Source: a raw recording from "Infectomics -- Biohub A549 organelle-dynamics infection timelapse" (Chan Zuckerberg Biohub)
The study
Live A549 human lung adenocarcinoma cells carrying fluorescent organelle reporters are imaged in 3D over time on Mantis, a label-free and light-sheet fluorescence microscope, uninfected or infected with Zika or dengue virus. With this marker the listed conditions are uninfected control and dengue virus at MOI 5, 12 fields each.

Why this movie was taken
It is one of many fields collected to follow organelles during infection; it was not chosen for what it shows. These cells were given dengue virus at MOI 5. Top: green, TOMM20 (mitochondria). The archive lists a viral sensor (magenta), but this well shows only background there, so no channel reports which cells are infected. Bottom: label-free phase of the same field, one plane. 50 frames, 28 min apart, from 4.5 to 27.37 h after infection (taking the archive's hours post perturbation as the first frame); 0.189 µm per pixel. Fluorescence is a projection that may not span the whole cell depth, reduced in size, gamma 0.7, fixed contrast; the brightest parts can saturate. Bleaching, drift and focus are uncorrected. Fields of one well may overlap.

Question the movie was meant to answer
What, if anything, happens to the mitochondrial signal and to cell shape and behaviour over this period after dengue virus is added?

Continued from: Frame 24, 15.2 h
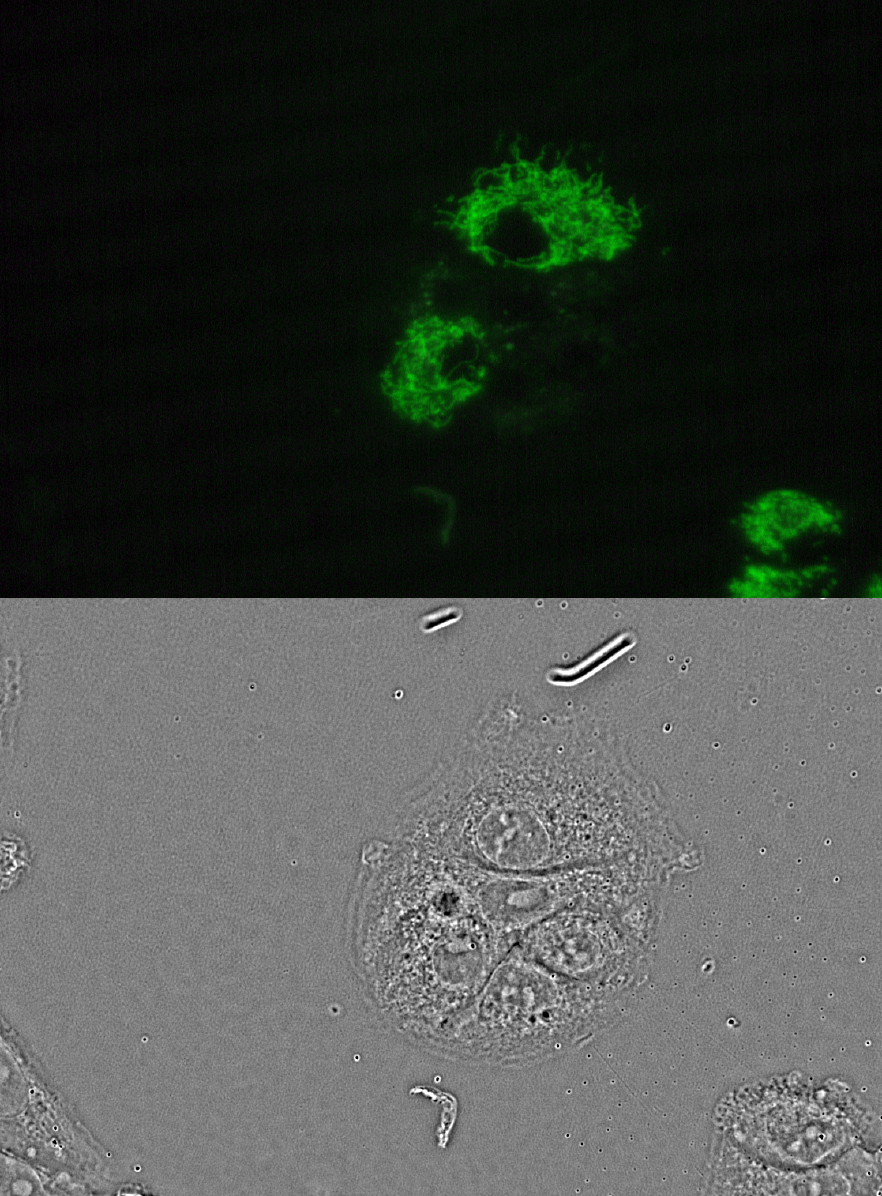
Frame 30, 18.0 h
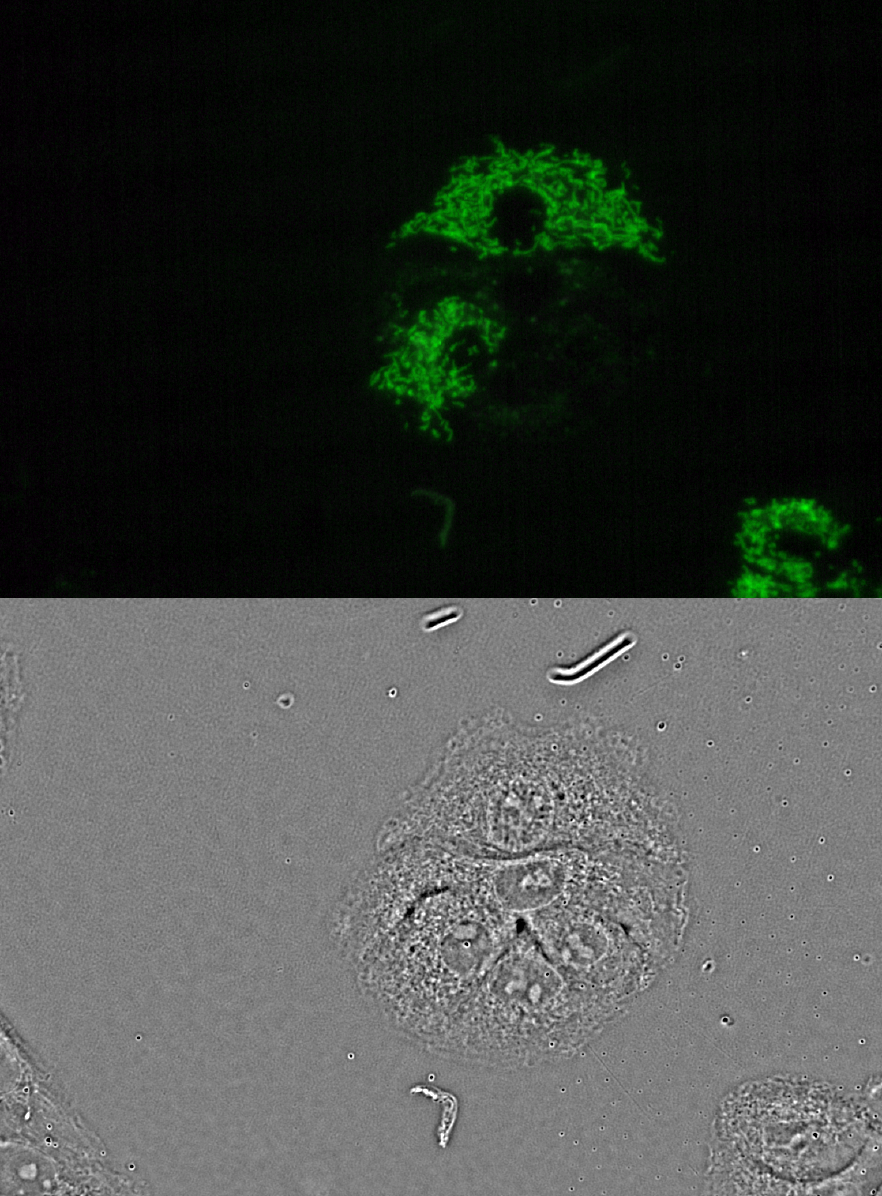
The bright island cells are shifting from long, connected mitochondria towards shorter rods as they change shape. In the upper cell, the long outward tubules of 15.2 h give way to a broad crescent of many separate short-to-medium pieces by 18.0 h, its ends reaching along the border with the cell beneath. Its pointed margin broadens by 16.2 h, and a ruffle at one shoulder comes and goes around 16.6–17.1 h. Its neighbour briefly rings its nucleus at 15.7 h, then opens to a C and also looks more broken up. Resolved pieces shorten modestly, from roughly 8 to 6.7 µm in the upper cell and 6.4 to 4.8 µm in its neighbour, comparing 12–15 h with about 18 h. Increased fission is plausible, from dengue or imaging stress, but flattening and focus could make pieces look more distinct; none looks swollen or collapsed.

The newborn daughter flattens and loses most of its marginal bumps, while its mitochondria spread from a cap to surround the nucleus from about 17 h. Its resolved pieces lengthen, from about 3 µm at 15–16.6 h to between 5 and 6 µm around 18 h, compatible with post-mitotic fusion, although flattening also separates and sharpens them.

The island's granular dark cluster stretches into a narrow arc beside the bright neighbour, so it may be vesicles spreading or a fold along that border. Separately, a dark gap opens by 15.7 h where the inner cells meet, probably an intercellular cleft.

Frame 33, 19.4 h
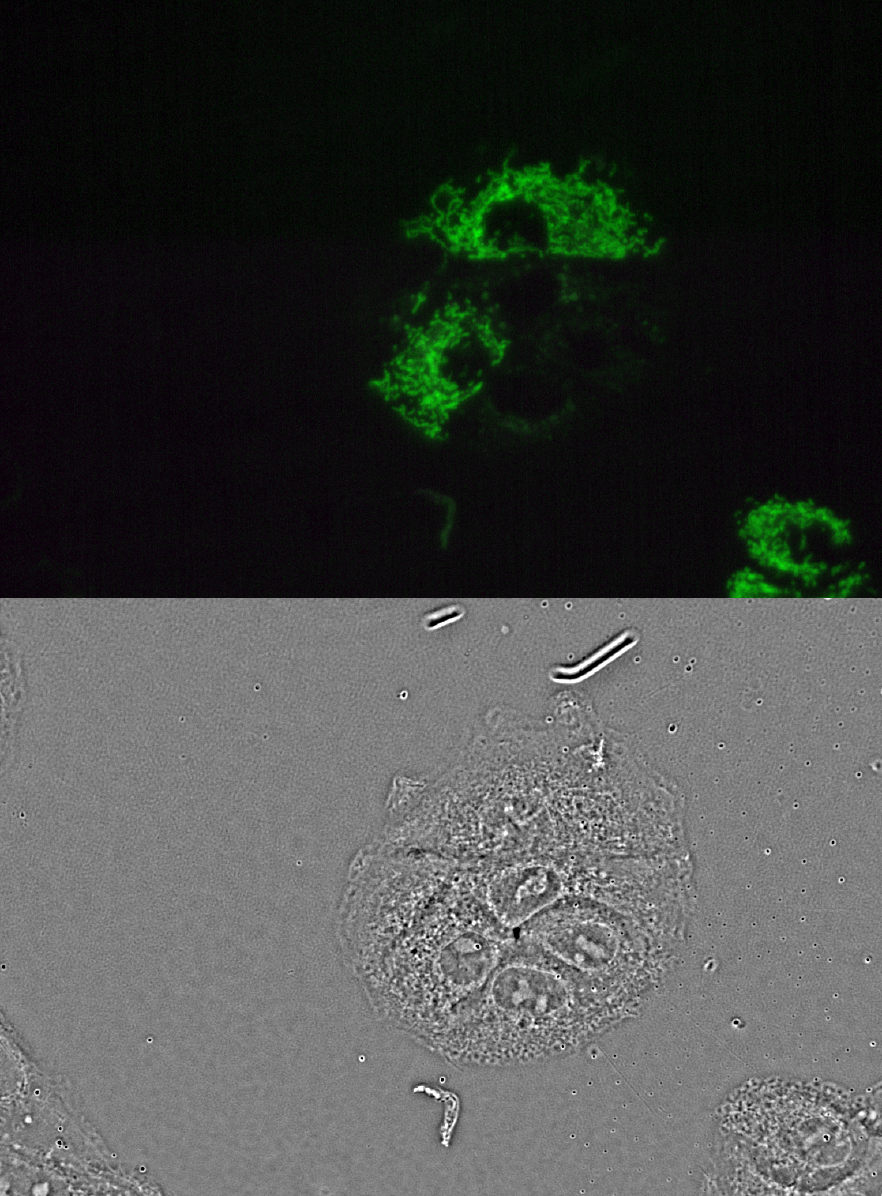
The island is relaxing at its centre while its outer edge keeps throwing out brief ruffles. The dark arc beside the bright neighbour's nucleus persists to 18.5 h, then largely fades by 19.4 h as the small central gap shrinks without closing and the dark lines between the inner cells soften. Both changes would fit a fold flattening as junctions tighten or cells settle, although focus may add to them and the arc could still have been vesicles. Ruffles appear at different points on the rim, at 18.5 h and 19.0 h, then on the upper cell's shoulder and tip at 19.4 h, consistent with local bursts of actin assembly.

The upper cell's border with the cell beneath straightens, and its mitochondria now end sharply along it. They pack more densely beside the nucleus, while curved, longer tubules reappear at one end, so the earlier shortening was not a steady trend. The neighbour's mitochondria close from a C into a more complete ring but stay mostly short; fission there remains plausible. The newborn daughter's form a loose ring of short-to-medium pieces, no shorter than at 18 h. None shows collapse, and nothing points specifically to dengue.

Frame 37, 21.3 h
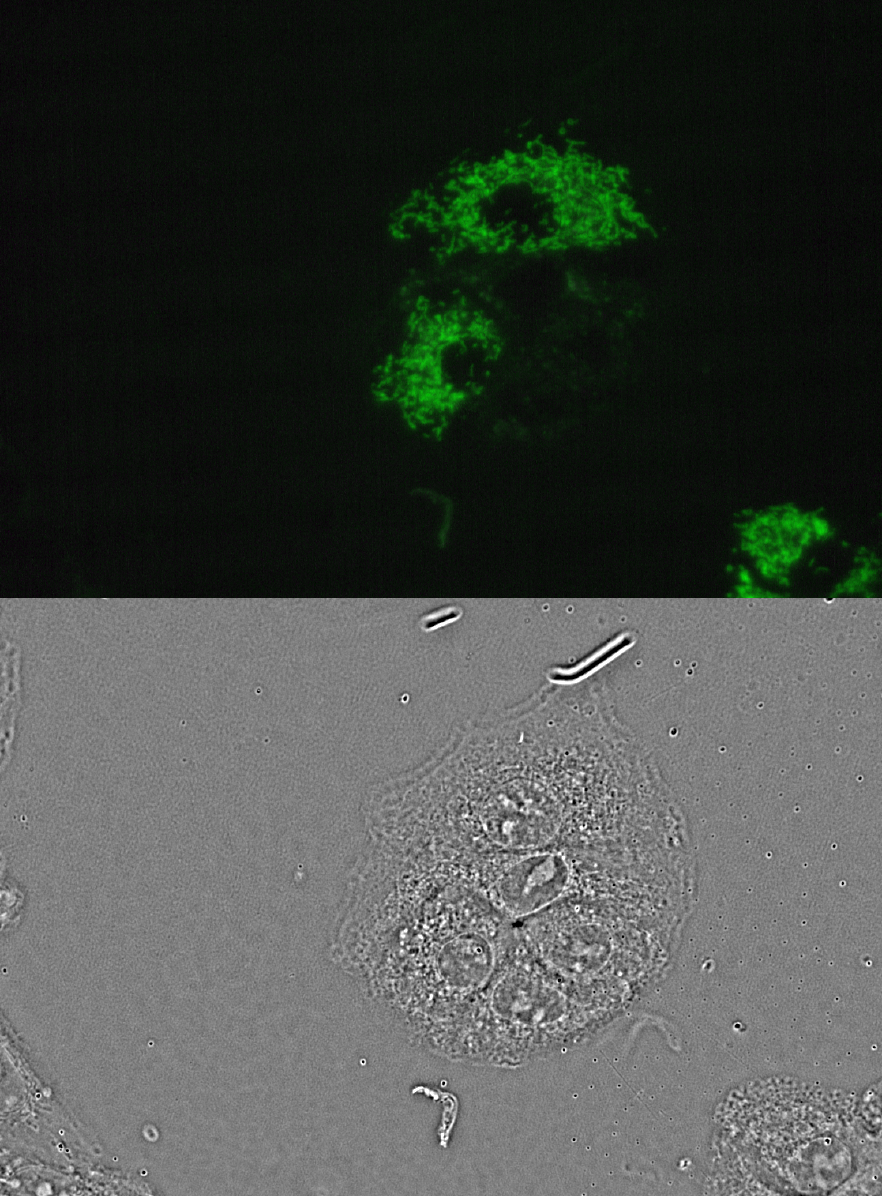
The upper bright cell is turning scattered ruffling into one outward pull. By 19.9 h its margin peaks toward the rod-like debris, and through 21.3 h it keeps a tapered tip there with inward-bowed flanks. The tip may have adhered to the debris, with actomyosin tension shaping the flanks. The refractile tuft over its cytoplasm shrinks away after 20.4 h, as a dorsal ruffle or fold might.

Its border with the cell beneath also loosens: TOMM20's straight edge bows by 20.4 h and is ragged by 21.3 h, as the dark border line fades, suggesting less junctional tension or a shift in overlap. A few long tubules extend toward the bright neighbour at 19.9 h, then largely disappear, so elongation is again transient. The neighbour's mitochondria stay short without swelling or collapse.

The newborn daughter's mitochondria collect into a dense cap on one side of its nucleus from 20.4 h. Repositioning with cell shape seems likelier than stress-driven clustering, but dengue cannot be excluded.

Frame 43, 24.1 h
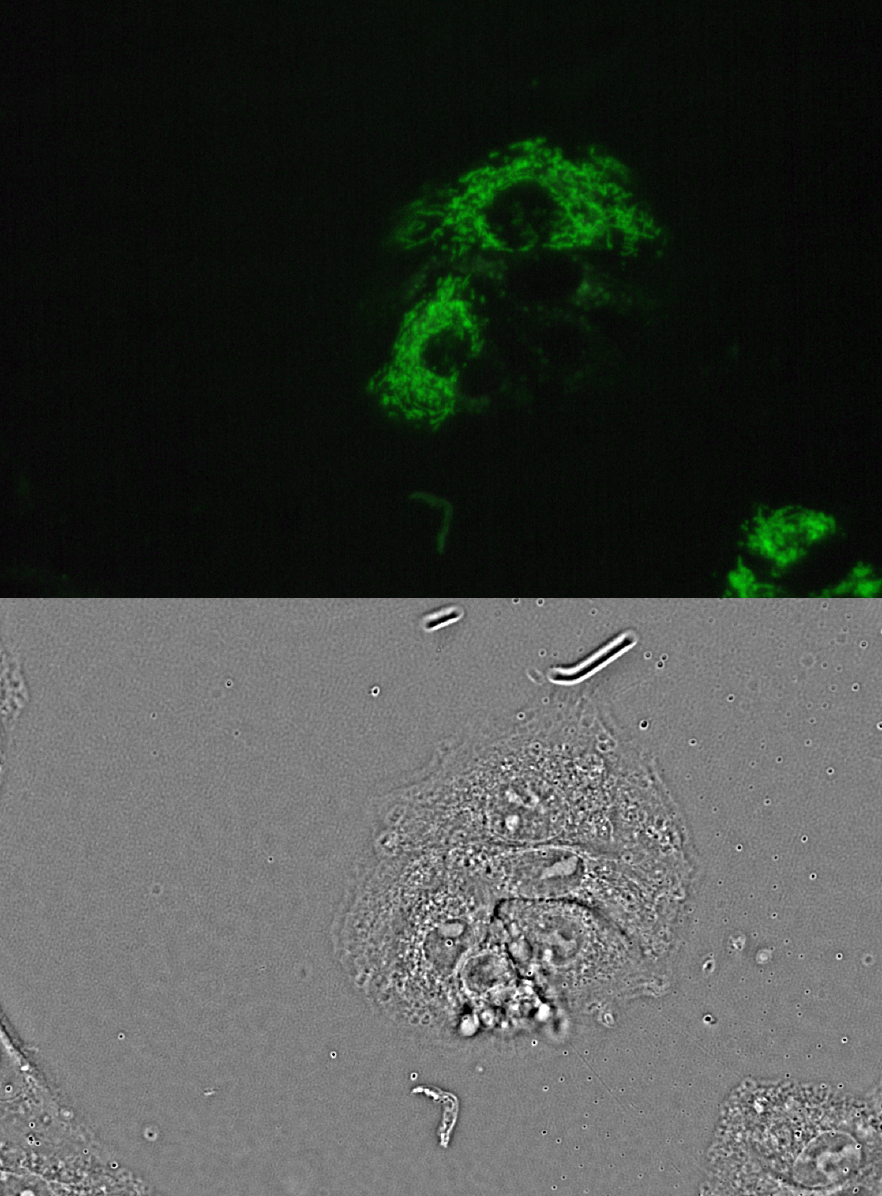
A nearly dark cell at the island's lower edge appears to be dying. The small central gap, which had never fully closed, widens from 22.7 h, and by 23.2–23.6 h dark lines run outward from it along the borders between the inner cells, suggesting contraction or weakening junctions. Within the next frame the cell collapses inward into refractile blebs around a smaller nuclear outline. The island's earlier mitosis gave a smooth ball, so apoptosis with caspase-driven actomyosin contraction fits better, although a bumpy mitotic rounding is not yet excluded. Its reporter is too weak to show what its mitochondria did first.

Dengue can kill cells at this stage, but light stress or background death could too, and this cell's infection is unknown.

The two bright cells stay spread. Apart from a few curved tubules at one end, the upper cell's mitochondria are now mostly short pieces, typically about 5 µm long against about 8 µm in its first hours. Its neighbour's pack into a narrower mass that opens beside the dying cell, perhaps as tension shifts. Neither shows mitochondrial collapse.

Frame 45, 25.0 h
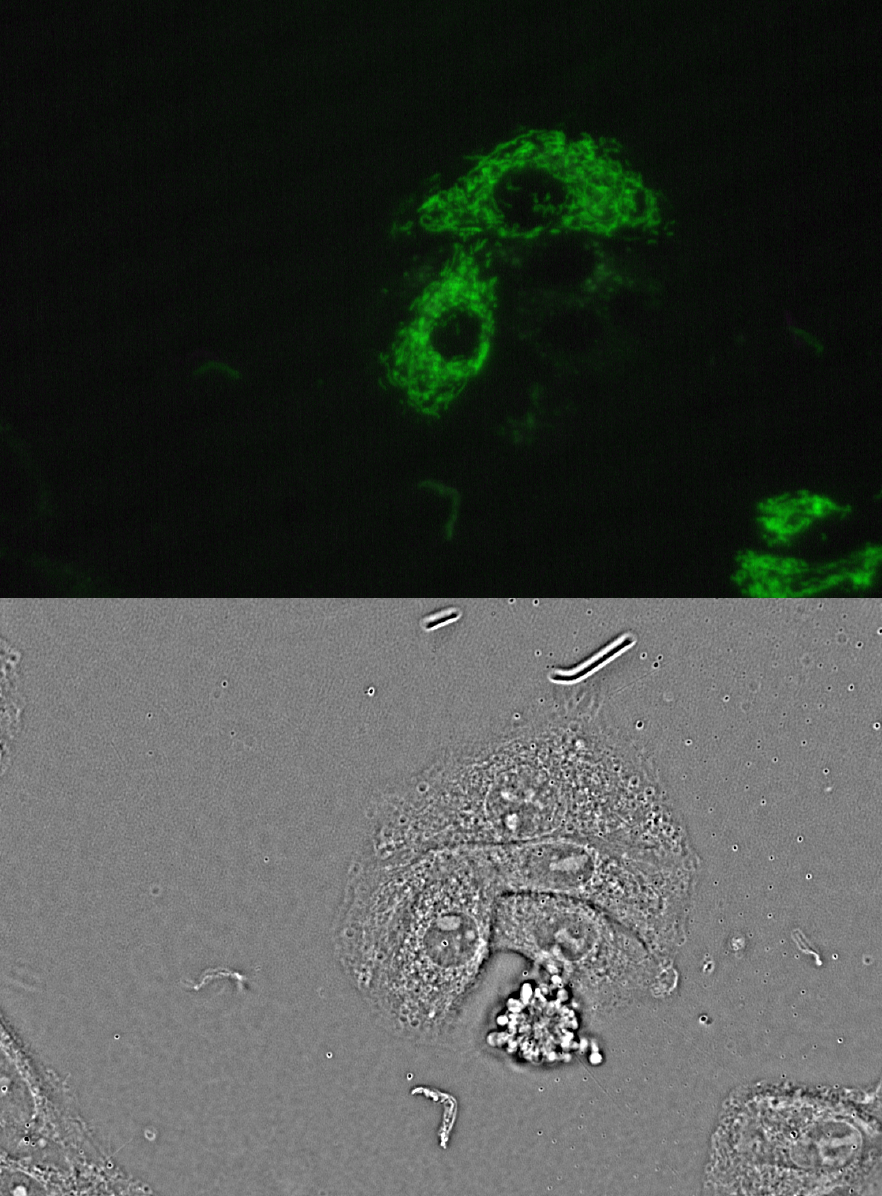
The collapsing island cell is probably dying by apoptosis. By 24.6 h it has pulled out of the island into a tight cluster of refractile blebs with no visible flat margin, and at 25.0 h it is still blebbing rather than smoothing into a ball or dividing. Dividing A549 cells can also bleb, but in uninfected fields such daughters respread within about one frame, so bumpy mitosis is now less likely. In other cells, caspase-activated ROCK1 drives such contraction and blebbing. Faint TOMM20 patches lie in the cluster at 25.0 h, too weak to show mitochondrial state. Its infection remains unknown, so dengue is only one possible cause.

The death leaves a gap with smooth, taut edges on the adjoining cells. It stays open at 25.0 h, and blebs still touch one neighbour. The bright neighbour's mitochondria close from a C into a ring by 24.6 h, probably because its border was released, though focus may contribute. The upper cell keeps a dense mesh of mostly short pieces, with some curved and looped ends. The survivors therefore show no spreading mitochondrial collapse.

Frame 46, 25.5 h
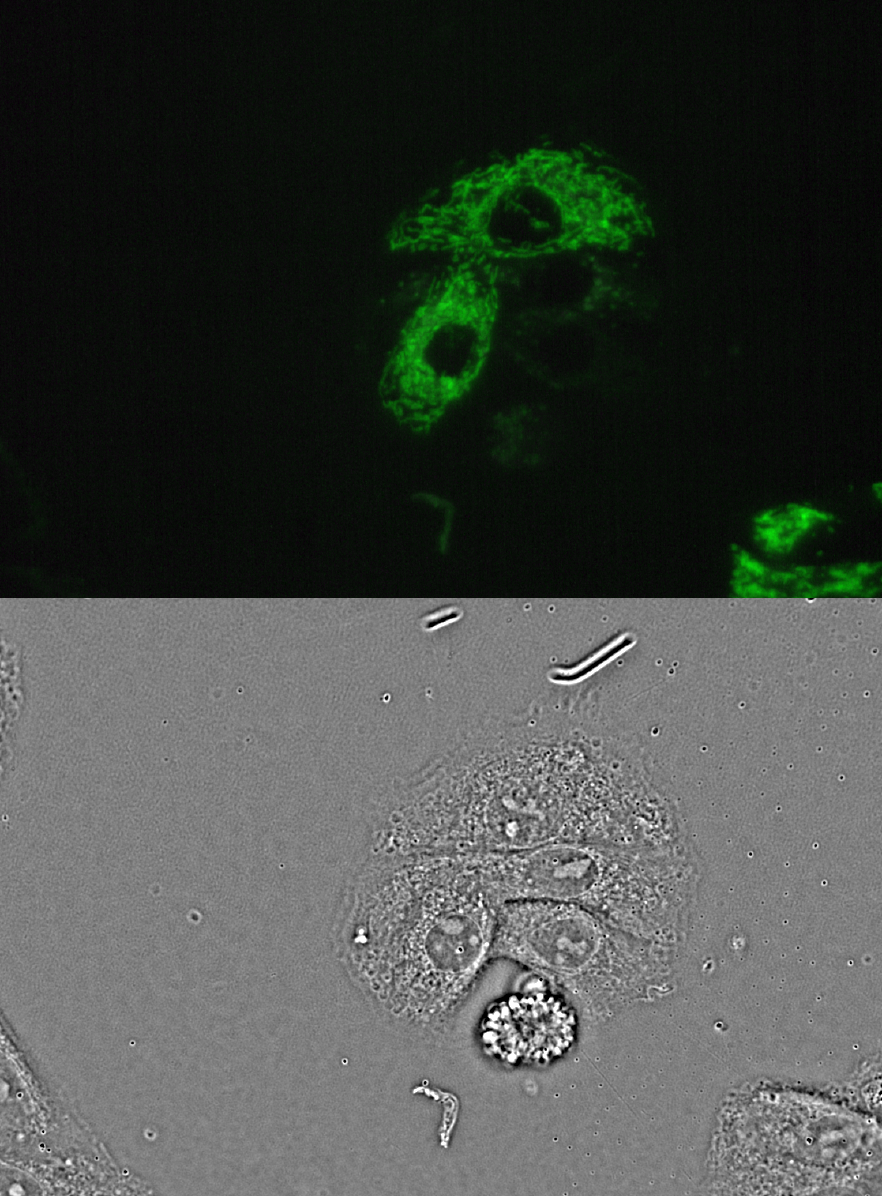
The collapsing cell is consolidating: its ragged cluster of blebs draws into a rounder, compact ball studded with short, more even bumps, with one larger smooth bleb facing the island. Its faint TOMM20 patches become a dim granular haze across the ball, probably mitochondria gathered in by the contraction, though thickness and blur prevent judging fragmentation. Continued actomyosin contraction during apoptosis still fits best, and the absence of any respreading more than an hour after collapse strengthens it. Without visible fragmentation into apoptotic bodies, a stalled, blebbing mitosis is not fully excluded.

The adjoining cells keep smooth, taut edges along the gap and have not closed it. The upper bright cell's mitochondria fan out as more aligned rods and tubules toward the bright neighbour's side and line its nucleus more completely, while its margin draws back slightly from the debris. The neighbour keeps its perinuclear ring. Neither shows mitochondrial collapse.

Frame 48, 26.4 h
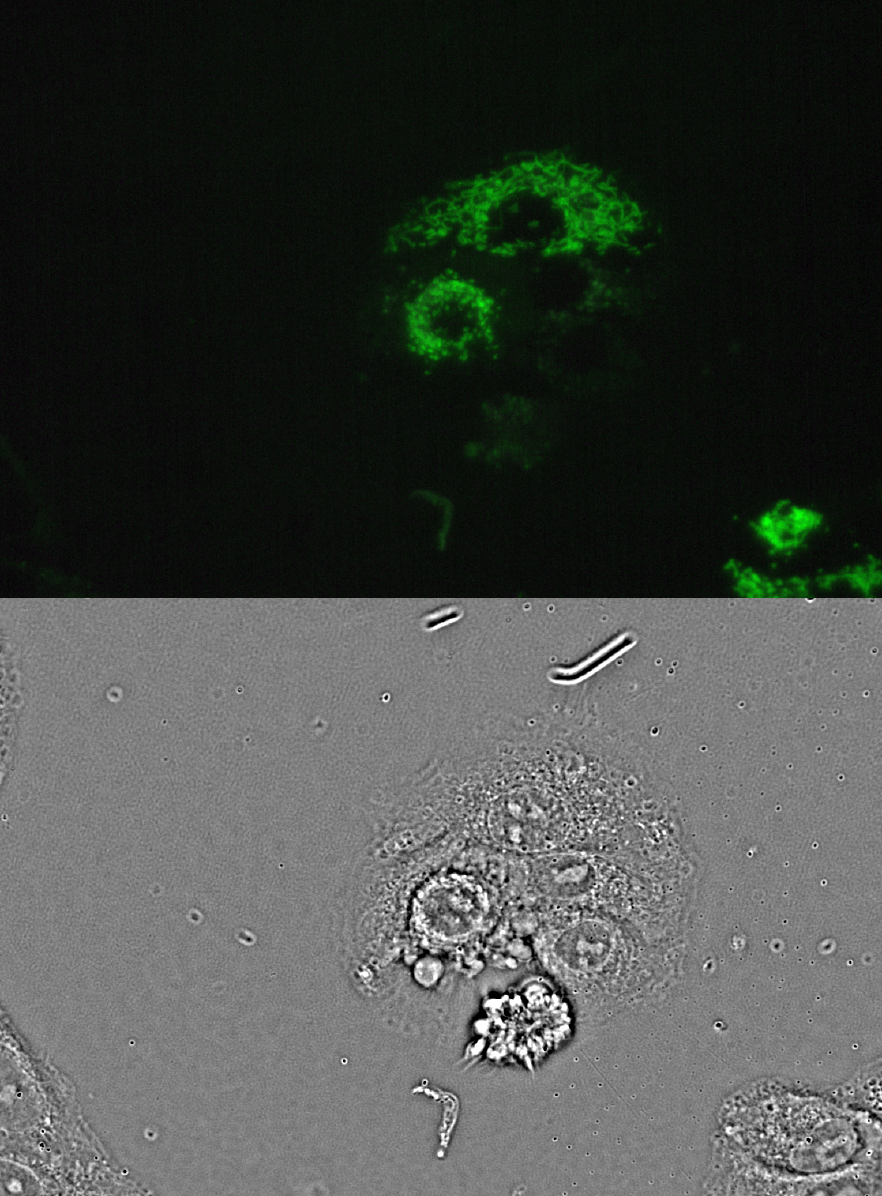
The bright neighbour beside the dying cell has now collapsed too, probably by apoptosis. At 26.0 h it is still spread, with short rods and tubules; by 26.4 h its TOMM20 signal is a tight ring of dots around the nucleus. Its body has contracted to a refractile rim, with smooth blebs toward the first dying cell. A thin granular sheet remains where it had spread, which may be its own footprint or the lamella of a dim cell beneath. Nucleolus-like structures remain visible, making mitosis less likely. In other cells, DRP1 and BAX/BAK drive such fragmentation during apoptosis, but TOMM20 cannot report outer-membrane permeabilisation.

The first collapsed cell becomes ragged and spiky without dividing, far longer than the island's earlier mitosis took, which strengthens apoptosis. The dark, taut borders between the survivors fade, probably as tension is released.

The upper cell's mitochondria change the other way: its dense mesh of short pieces opens into a looser net of longer, curved tubules. Fusion under mild stress could do this, as could thinning of the cell, which separates the tubules. The two adjacent deaths could reflect dengue, light stress, damage from the first death or chance.

